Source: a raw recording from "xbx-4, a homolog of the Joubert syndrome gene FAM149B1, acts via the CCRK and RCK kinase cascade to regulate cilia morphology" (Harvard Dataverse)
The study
The authors study XBX-4, the worm homolog of the Joubert syndrome protein FAM149B1, in sensory cilia. They filmed GFP-tagged XBX-4 in live wild-type worms and dyf-18 mutants (DYF-18 is the worm CCRK kinase), in amphid and phasmid neurons and in the olfactory neuron AWA.

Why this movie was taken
It is one of many recordings made for kymographs and particle velocities. All recordings were deposited, including those filed as not moving or discarded; which group this one belongs to is not stated. It shows the head of a dyf-18(ok200) mutant. Grey is XBX-4::GFP, expressed from a gpa-4-derived AWA promoter (promoter and tag order inferred from the file name). Dendrites and tissue autofluorescence may also appear. One channel, single plane, 135 frames 0.301 s apart, 0 to 40.3 s; full field 512 x 512 px, 0.133 µm per pixel. No stimulus is recorded; age, immobilisation and orientation are unknown. Smoothed, fixed contrast, gamma 0.65; bright spots may clip, and bleaching is uncorrected. Probably motion-aligned: shifting black edges and whole-image jumps or rotations can be artefacts.

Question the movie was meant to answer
Where is XBX-4::GFP in the AWA cilia of a dyf-18 mutant, and does any of the signal move along them, in which direction and how fast?

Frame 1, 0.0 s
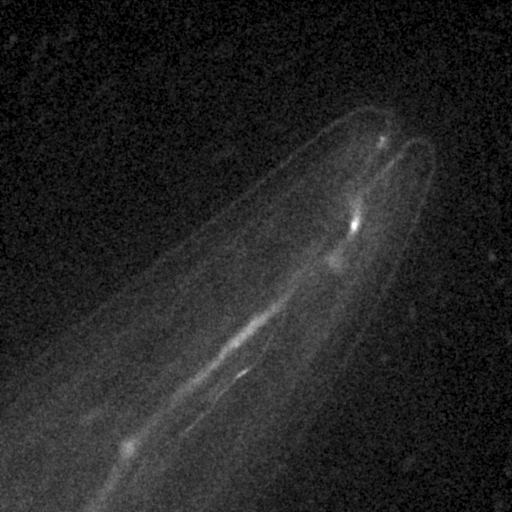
The system is the sensory end of the AWA olfactory neurons. Each extends a long dendrite to the nose, where a cilium, branched in wild type, lies embedded in the amphid sheath and detects odours. In worm cilia, kinesin-2 motors carry intraflagellar transport (IFT) trains from the base toward the tip, and dynein-2 brings them back. DYF-18/CCRK is known to restrain ciliary length and shape the AWA cilium, with XBX-4 acting on it (PMC9391949). The test is whether XBX-4::GFP still enters and moves along AWA cilia without DYF-18.

The worm's nose shows two lips in outline around the mouth, with the faint buccal walls running back between them. The strongest signal is a compact spot about 14 µm behind the nose tip, with a weaker streak extending forward to where the buccal walls meet. Behind it a long strand runs midway between the two body outlines. That position fits autofluorescent lining of the buccal cavity and pharyngeal lumen better than an AWA dendrite and ciliary base, which lie to the sides, although XBX-4::GFP at the spot is not excluded. The thinner process beside the strand, 3 to 4 µm off the midline and more than 30 µm behind the lips, carries one short bright segment and is more likely dendrite than cilium. One frame cannot show whether any of this protein is moving.

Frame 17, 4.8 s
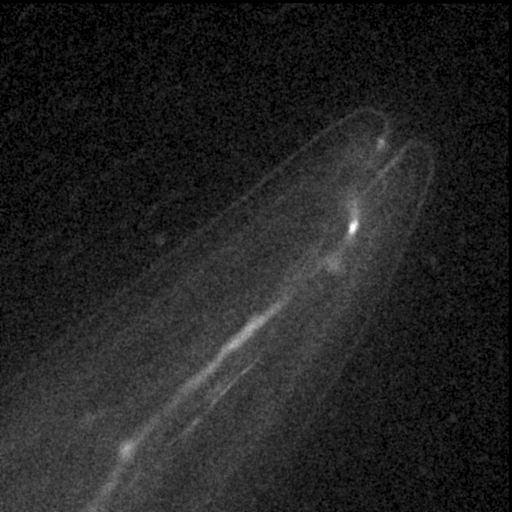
Signal is already travelling away from the nose along the thin process, which is probably a dendrite, so this would be traffic toward the cell body. The short bright segment present at the start does not simply fade: it slides back almost 9 µm in about 4.5 s, near 1.9 µm/s, dimming on the way. A second packet follows from 1.8 s, covering about 6 µm by 4.8 s, and a third enters at the front from 3.0 s. These steady tracks make moving XBX-4::GFP cargo likelier than a process drifting through focus. In AWA dendrites the receptor ODR-10 is known to travel from the cilium base toward the cell body (PMC11593760), so the route has a precedent. The motor is not shown.

The compact spot near the nose stays anchored. It and its forward streak shift by about 0.4 µm together with the lip and the knot on the midline strand, so most of that is movement of the head or of the image alignment. No packet leaves it, although one at usual worm IFT speeds, roughly half to one micrometre per second, could have travelled several micrometres. A held protein pool or autofluorescent lining would both behave this way.

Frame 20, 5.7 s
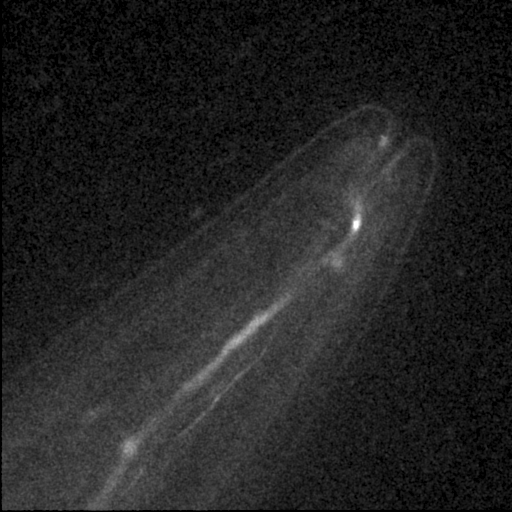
Packets keep moving away from the nose along the thin process. In 0.9 s the two already on it each move back nearly 2 µm, and a new one appears at the front end at about 5.4 s. Its arrival explains why the process becomes visible about 3 µm farther toward the nose: a dendrite could not grow that far in under a second, but an already present, bent stretch lights up when cargo enters it. The brighter point farther back is also moving, at about 2 µm/s.

The compact spot stays put within the tissue, its 0.6 µm shift shared in direction by the lip point and the far-back knot.

The midline strand can be traced around a bend into the compact spot. Pharyngeal lumen opening into the buccal cavity would join this way, and the strand's course along the body midline favours that over a dendrite.

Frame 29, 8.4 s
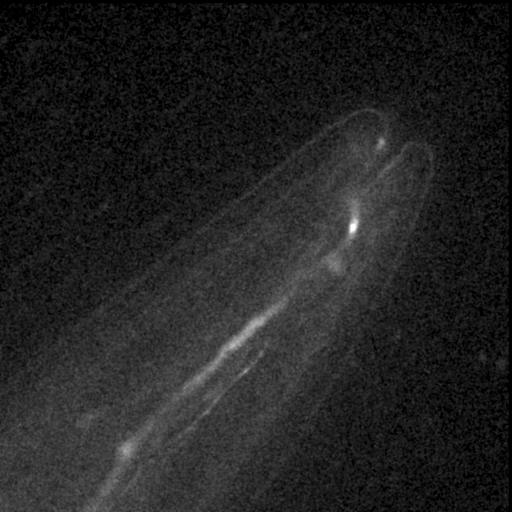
One packet dominates the thin process and travels back along it. Having entered near the front end, it moves about 5 µm away from the nose between 5.7 and 8.4 s, at about 2 µm/s, while the packet ahead of it continues back until about 6.3 s and then fades. The brightest stretch now lies about 6 µm nearer the nose than the bright point at 5.7 s because it is a different, later packet, not cargo that moved forward. Brief patches between them do not form a forward track.

The compact spot makes no journey of its own: it shifts about 0.5 µm with the lip point and far-back knot. A train at usual worm IFT speeds could cover one to three micrometres in 2.7 s, yet nothing leaves the spot or travels along its streak. That fits fixed autofluorescence or a retained pool, and a faint train could still be hidden by the glare.

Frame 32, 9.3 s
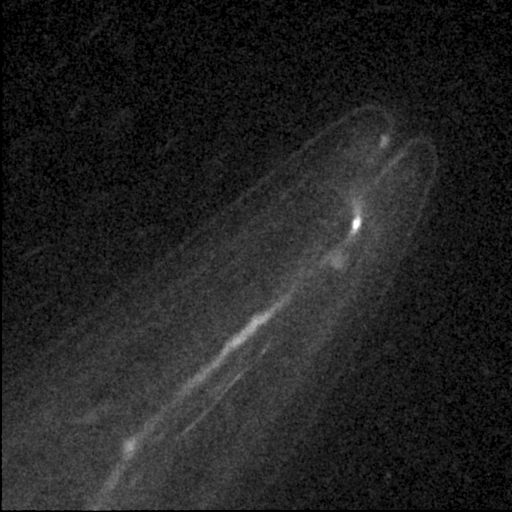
The packet on the thin process continues away from the nose, covering nearly 2 µm in 0.9 s. This is why the brighter forward stretch disappears: its cargo has moved toward the middle of the process, leaving the front dimmer and more even. A fainter packet may follow close behind it. The process itself hardly changes its reach.

The compact spot again stays put within the tissue. The spot, lip point and far-back knot all shift by 0.5 to 0.7 µm in the same direction, so head movement or image alignment accounts for it. Over 0.9 s, a train at usual worm IFT speeds would cover only about half to one micrometre, so this interval is a weak test of the streak. The streak flares slightly at its front, where the buccal lining opens, which keeps cuticle the likelier source there.

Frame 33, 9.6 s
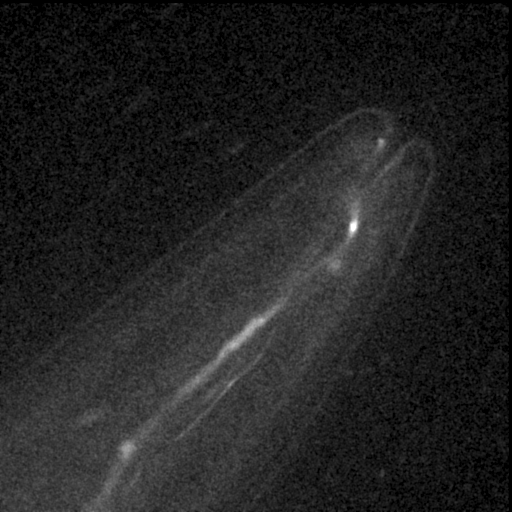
The packet on the thin process takes one more step away from the nose. The brighter short stretch near the middle of the process lies about 0.6 µm farther back than 0.3 s before, as expected for the packet followed since 5.4 s at about 2 µm/s. A step this small would mean little alone, but it falls on the same straight track.

The compact spot shows no movement of its own: it, the lip point and the far-back knot all shift together by 0.3 to 0.6 µm. A slow train at usual worm IFT speeds would advance less than this shared shift, so the interval says almost nothing about the streak.

The slight flare at the front of the streak has narrowed again while the cuticle outline looks crisper, so the flare should not be counted as evidence for ciliary branching.

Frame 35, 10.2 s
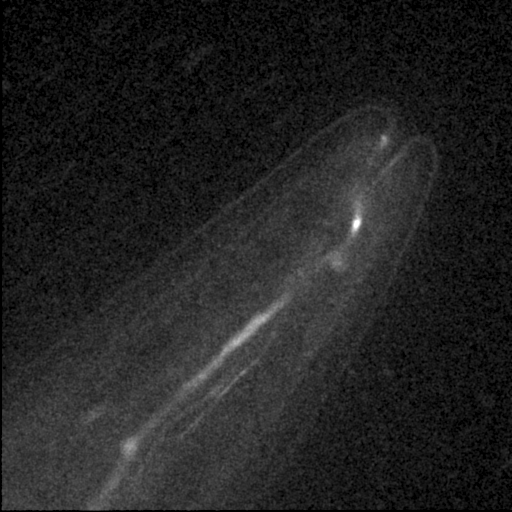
One packet fades as another enters the thin process. The packet that had crossed from the front end is last seen near the middle at about 9.9 s, some 9 µm from where it appeared, and may have left focus or dispersed. From 9.6 s a weaker one enters at the front and also moves away from the nose. Traffic therefore comes as separate packets, all so far in one direction.

The process now looks like short parallel segments. Part of this is the uneven filling by packets, and part is a broader, fainter fibre that lies between it and the midline strand and stays in place.

The compact spot, lip point and far-back knot shift the same way by 0.4 to 0.6 µm, so head motion or image alignment carries them, and nothing leaves the spot. The weaker patch just behind the spot becomes broader and more diffuse, more likely through defocus than spreading protein.

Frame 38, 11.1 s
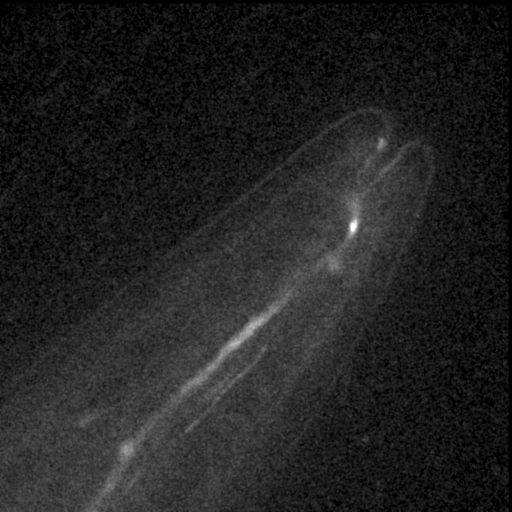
A weak packet moves back through the bent front of the thin process, covering about 1.5 µm in 0.9 s. With little bright cargo elsewhere, the process appears as one smooth line about 15 µm long with a bent forward end, which is its lasting shape. The fainter fibre between it and the midline strand remains and shows no moving packet.

The compact spot again stays fixed within the tissue. It, the lip point and far-back knot shift about 0.6 µm the same way, and no particle leaves the spot, although a train at usual worm IFT speeds would cover only 0.5 to 0.9 µm.

The front of the streak flares again while the lip outline is sharp, so a structure, probably the opening buccal lining, may be passing through focus.

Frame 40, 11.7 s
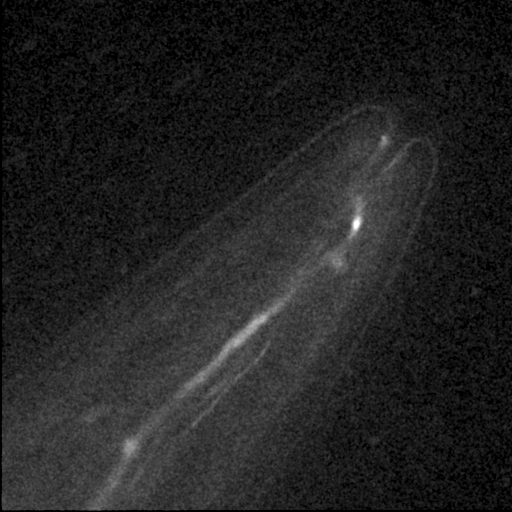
The packet near the front of the thin process keeps moving away from the nose. The dot seen at its forward end at 11.4 s lies on the track of the packet that entered at about 9.6 s, and by 11.7 s that packet is about half a micrometre farther back and dimmer. The dot is therefore better read as cargo passing the bend than as the tip tilting through focus. The change in brightness may still reflect focus.

The compact spot stays where it is in the tissue. Over 0.6 s the spot, lip point and far-back knot shift about 0.5 to 0.7 µm the same way, and no particle leaves the spot, though a train at usual worm IFT speeds would cover only 0.3 to 0.6 µm.

The buccal wall, which ran back almost to the forward streak, now fades short of it, and the flare narrows while the streak persists. The flare probably belongs to the buccal lining.

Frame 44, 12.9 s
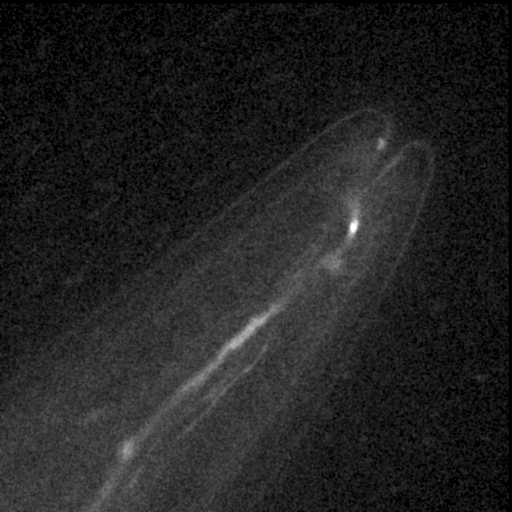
Another packet enters the thin process. The one passing the bend at 11.7 s moves back about another micrometre and is lost at about 12.3 s. The dot that stands apart at the forward end at 12.6 s is a new packet arriving, not the earlier dot returning, and by 12.9 s it has begun to move back as well. A further patch near the middle starts moving at about the same time. Repeated arrivals at one end, each followed by the same rearward run, argue for transport rather than a bent tip flickering in focus.

The compact spot remains held in place. Over 1.2 s the spot, lip point and far-back knot shift together by 0.6 to 0.8 µm, and no particle separates from the spot or advances along its streak, although glare could hide a faint one.

The buccal wall again runs back almost to the streak, whose front broadens at the same time, which supports the flare being buccal lining rather than protein entering ciliary branches.

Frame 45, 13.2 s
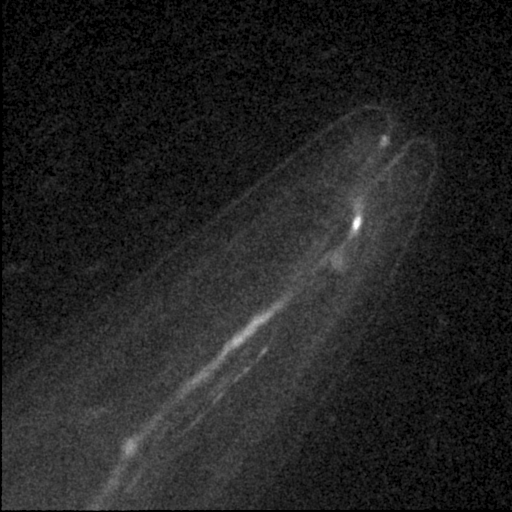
The new packet moves off the front of the thin process. The visible end drops back about 1 µm because its brightest point is cargo: from its appearance at 12.6 s to 13.2 s the packet covers about 1.3 µm, near 2 µm/s, the usual speed here. A second packet a few micrometres ahead moves the same way.

The compact spot makes no journey of its own. In this 0.3 s the spot, lip point and far-back knot shift the same way by 0.6 to 0.7 µm, so the head or the alignment moved, and this interval cannot test for IFT in the streak.

Faint buccal walls from both lips now converge on the front of the streak, which favours cuticle lining there. The diffuse patch behind the spot lies more clearly beside the strand, so it may be a separate structure at another depth.

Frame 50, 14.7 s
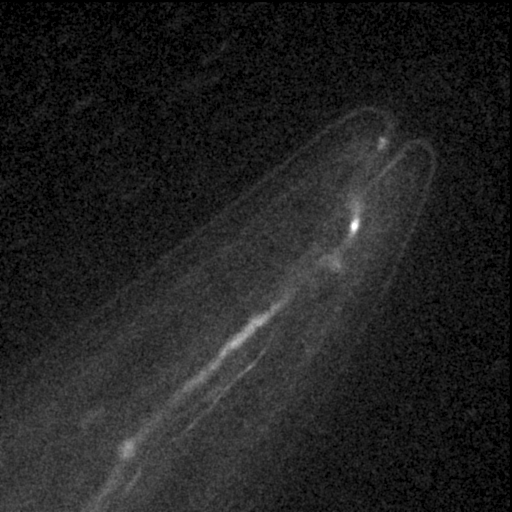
Two packets run one behind the other away from the nose. The leading one is followed back to about 14.1 s, and the brighter one behind it moves nearly 3 µm over the interval, both at about 2 µm/s. What looked like a fixed end dot is this brighter packet leaving the front; once it has moved on, the faint bent tip it passed through is visible again. The packets keep their spacing, as separately loaded cargo would.

The compact spot stays anchored over 1.5 s, a fairer test than a single frame. Spot-to-lip spacing is unchanged within the measurement, whereas a train at usual worm IFT speeds could cover 0.75 to 1.5 µm, yet none emerges from the spot.

A short segment sharper beside the strand, behind the knot, roughly continues the line of the process and of the fainter fibre next to it, so it may be a farther stretch of one of them crossing the focal plane. The patch behind the spot now appears joined to the strand, so its separateness is less secure.

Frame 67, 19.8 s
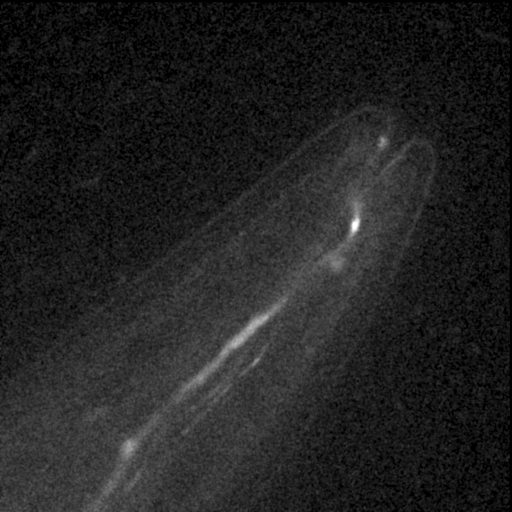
Cargo continues to leave the nose region through the thin process. The brighter packet runs on from 14.7 s to about 17.8 s, completing more than 10 µm at 2.1 µm/s, and another bright one enters at the front at 17.5 s and moves back about 4.5 µm by 19.8 s. The process looks broken into short segments because these packets, weaker ones and the fainter neighbouring fibre light it unevenly. The bright stretch near the forward end is the newer packet.

The compact spot stays anchored through 5.1 s. The spot, lip point and far-back knot end within about 0.2 µm of where they began. A train at usual worm IFT speeds could cover about 2.5 to 5 µm, yet none can be followed out of the spot or along its streak, although packets on the thin process are easily followed in the same frames. This strengthens the case for a static structure there, without separating retained protein from autofluorescent lining.

The patch behind the spot sits rounder at the strand's side, so a separate structure regains some support.

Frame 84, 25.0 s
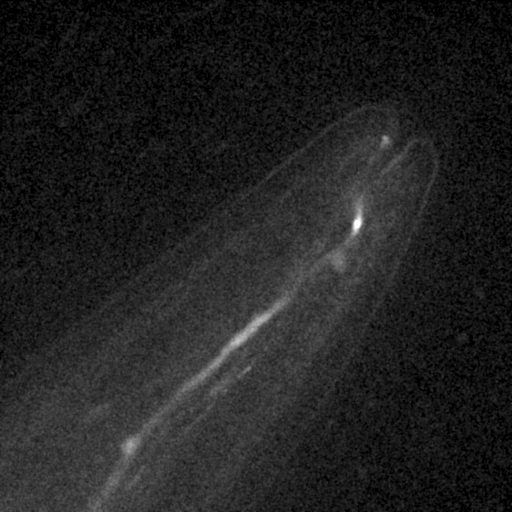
Three packets pass along the thin process, all away from the nose. The bright one of 19.8 s moves on about 6 µm before fading at about 22.3 s, a second runs from 20.5 s to about 24.7 s, and a third is picked up near the front at 23.5 s and is still moving at 25.0 s. Their speeds, 1.8 to 2.1 µm/s, match earlier packets. The weaker bright stretch now 1.5 to 2 µm farther from the nose is the third packet, not the first one creeping backward.

The compact spot remains anchored for another 5.2 s. The spot, lip point and far-back knot finish within 0.2 to 0.4 µm of where they began, shifted in similar directions. A train at usual worm IFT speeds could cover about 2.5 to 5 µm, yet none leaves the spot. The front of the streak flares and narrows again, with no packet advancing along it.

The midline strand now runs almost unbroken into the spot while the diffuse patch stays at its side, which favours a separate structure or a side bulge.

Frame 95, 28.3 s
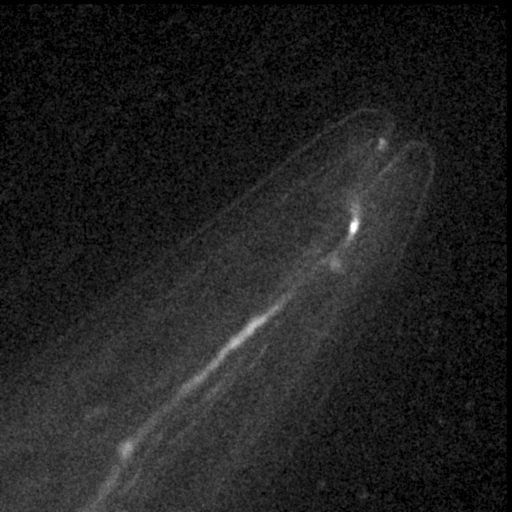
One packet finishes its run along the thin process and another starts. The packet of 25.0 s moves back about 4 µm and fades near the middle at about 26.8 s. At 28.3 s a new one shows near the front, which is why the bright end now lies 4 to 5 µm closer to the nose. The process did not grow, and its cargo did not turn round; no continuous forward track joins the two positions.

The compact spot stays anchored for 3.3 s, when a train at usual worm IFT speeds could cover about 1.6 to 3.3 µm. The spot, lip point and far-back knot shift together by 0.5 to 0.6 µm, which is probably image alignment or the head moving. No particle can be followed out of the spot. The streak broadens at its front without a packet advancing along it, again fitting a change of focus near the buccal lining.

The strand dims just behind the side patch while that patch becomes more distinct, which supports a separate structure or side bulge.

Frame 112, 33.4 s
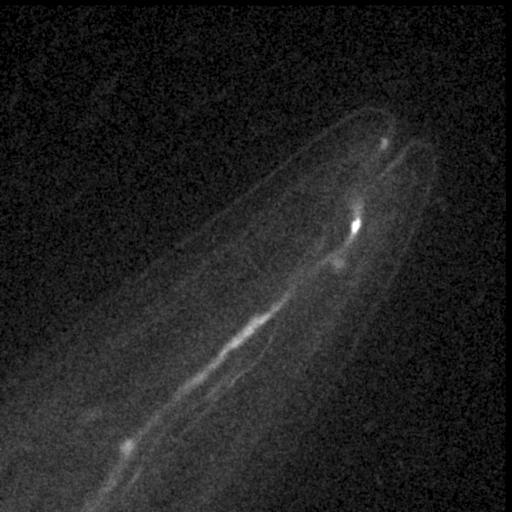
Rearward traffic continues along the thin process. The packet that showed near the front at 28.3 s can be followed, with one dim gap at about 30.1 to 30.4 s, for roughly 8 µm until 32.5 s, and another travels from 31.0 s to the end of the interval. Both keep to nearly 2 µm/s. As the packets pass back, the front is left as a smooth line curving toward the midline strand, visible about 2 to 3 µm farther forward. The body outline on that side also becomes clearer, so a change of focus may add to this.

The compact spot stays anchored for another stretch of about 5 s. The spot, lip point and far-back knot finish only 0.2 to 0.4 µm from where they began, displaced together. No particle can be followed from the spot through the still-diffuse streak, so movement there remains undetected, not excluded.

The strand's dim stretch fills in while the side patch stays distinct, again favouring a separate structure or side bulge. A faint short line on the strand's opposite side could be another process, but cannot be identified.

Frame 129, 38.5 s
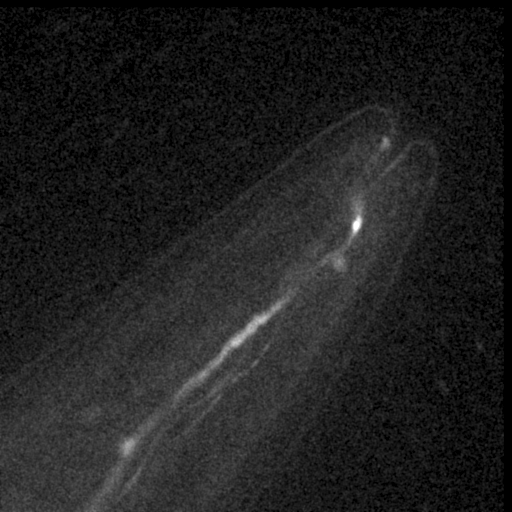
Packets follow each other more closely along the thin process. One carried over from before fades at about 34.6 s. A second runs from 35.2 s through 38.5 s, covering about 7 µm, a third follows it from 36.4 s, and a fourth appears at the front at about 38.2 s. All move away from the nose at 1.8 to 2.1 µm/s. The broken appearance at the end of the interval comes largely from these spaced packets, with dim gaps between them, and from the fainter fibre alongside. Their closer spacing may reflect more cargo or steadier focus at the front.

The compact spot stays anchored through another stretch of about 5 s, ending less than 0.2 µm from where it began, like the lip point and far-back knot. A train at usual worm IFT speeds could cover about 2.5 to 5 µm, yet none can be followed out of the spot or along its streak. Faint buccal walls from both lips again converge on the front of that streak, which keeps cuticle lining the stronger alternative to a cilium.

The faint line on the strand's opposite side has dissolved into haze, so it still cannot be identified as a process.

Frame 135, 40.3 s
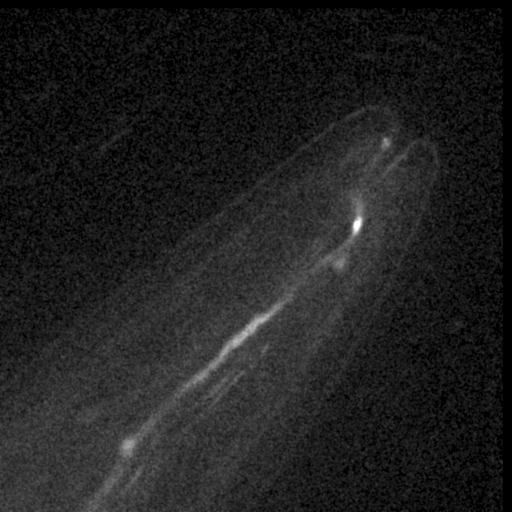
Three packets move away from the nose along the thin process at once, and the gaps between them give it its broken look. Two carried over from before each move back about 3 µm, and the last enters at the front at about 38.8 s.

The compact spot stays anchored to the end, moving less than 0.2 µm over 1.8 s. The forward streak sharpens into a slight hook toward one lip, but no packet advances along it, so focus explains this better than protein entry.

Across 40 s, about eighteen packets can be followed along this process, all rearward, at 1.5 to 2.1 µm/s with a typical speed of 2 µm/s. No forward traffic stands out. If the process is an AWA dendrite, this is transport of XBX-4::GFP toward the cell body, as seen there for ODR-10 (PMC11593760). Worm dendrites can have mostly minus-end-out microtubules (PMC3591006), along which a kinesin would run this way, but the motor is a guess. The midline spot, streak and strand carry no visible traffic. The spot brightened by about 10% over the recording while surrounding tissue faded, which could be slow focus drift or accumulating protein. A cilium is still not identified, so ciliary entry in this dyf-18 mutant remains unresolved.

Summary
AWA neurons detect odours with cilia near the nose, at the ends of long dendrites. In worm cilia, kinesin-2 carries IFT trains outward and dynein-2 returns them, while DYF-18/CCRK restrains ciliary length and XBX-4 acts on DYF-18 (PMC9391949). The movie tests whether XBX-4::GFP still reaches and moves along AWA cilia when DYF-18 is missing.

From 0 to 40.3 s, packets of signal travelled away from the nose along the thin process beside the midline strand, about 32 to 50 µm behind the lips. About eighteen could be followed, for example from 1.8 to 5.7 s, 5.4 to 9.9 s, 12.6 to 17.8 s, 17.5 to 22.3 s and 36.4 to 40.0 s, covering up to 10 µm each. Their passage explains why the process repeatedly seemed to lengthen, lose its end dot or break into segments. The strongest signal, a compact spot about 14 µm behind the nose tip, stayed anchored with its forward streak, moving less than 1 µm and only with the head or the alignment. It brightened by about 10% while the tissue faded, through focus drift or accumulation.

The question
The movie answers the question for movement along a process, but not in an identified cilium. The movement runs rearward, toward the cell body if the process is an AWA dendrite, at 1.5 to 2.1 µm/s and typically 2 µm/s. Forward traffic is not detected. That is faster than the usual half to one micrometre per second of worm IFT trains, and AWA dendrites are known to carry the receptor ODR-10 from cilium base to cell body (PMC11593760), so dendritic transport is the likeliest reading. A very long, recurved cilium is less likely this far back, and the neuron itself has no independent marker.

Location in the cilium stays open. The spot, streak and strand lie along the body midline where the buccal walls converge, which favours autofluorescent buccal and pharyngeal lining, and they carry no visible traffic. In three other dyf-18 recordings the signal instead fills long looped filaments near the nose, and two of these show one-way movement at about 0.8 and 1.6 µm/s; no such filament is in focus here. Wild type gave no comparable dendritic measurement, so none of this can be attributed to losing DYF-18.

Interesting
1. Traffic on the thin process is one-way. Rearward packets could be XBX-4::GFP returning from the ciliary base, or vesicles that carry it; forward cargo may be too faint or diffuse to see. Confidence is high in the movement, direction and speed, moderate that the process is an AWA dendrite. A red AWA membrane marker, photobleaching of one stretch, and conditional loss of candidate kinesins or dynein would test this, with wild type filmed in the same plane.

2. One lip carries a bright point from 0.0 to 40.3 s, well ahead of the main spot. It could be XBX-4::GFP held in a distal cilium, or autofluorescent cuticle of another sense organ. Confidence is high that it persists and low about its identity. GFP-negative dyf-18 worms and a z-stack would separate these, and would settle the spot and strand as well.

3. A weaker patch about 5 to 6 µm behind the spot looks diffuse at 12.9 s and more distinct beside the strand at 40.3 s. It might be an AWA ciliary base out of focus, or a non-neuronal cell. Confidence is moderate that it is separate from the strand and low that it is AWA. A z-stack with AWA and transition-zone markers would test this.

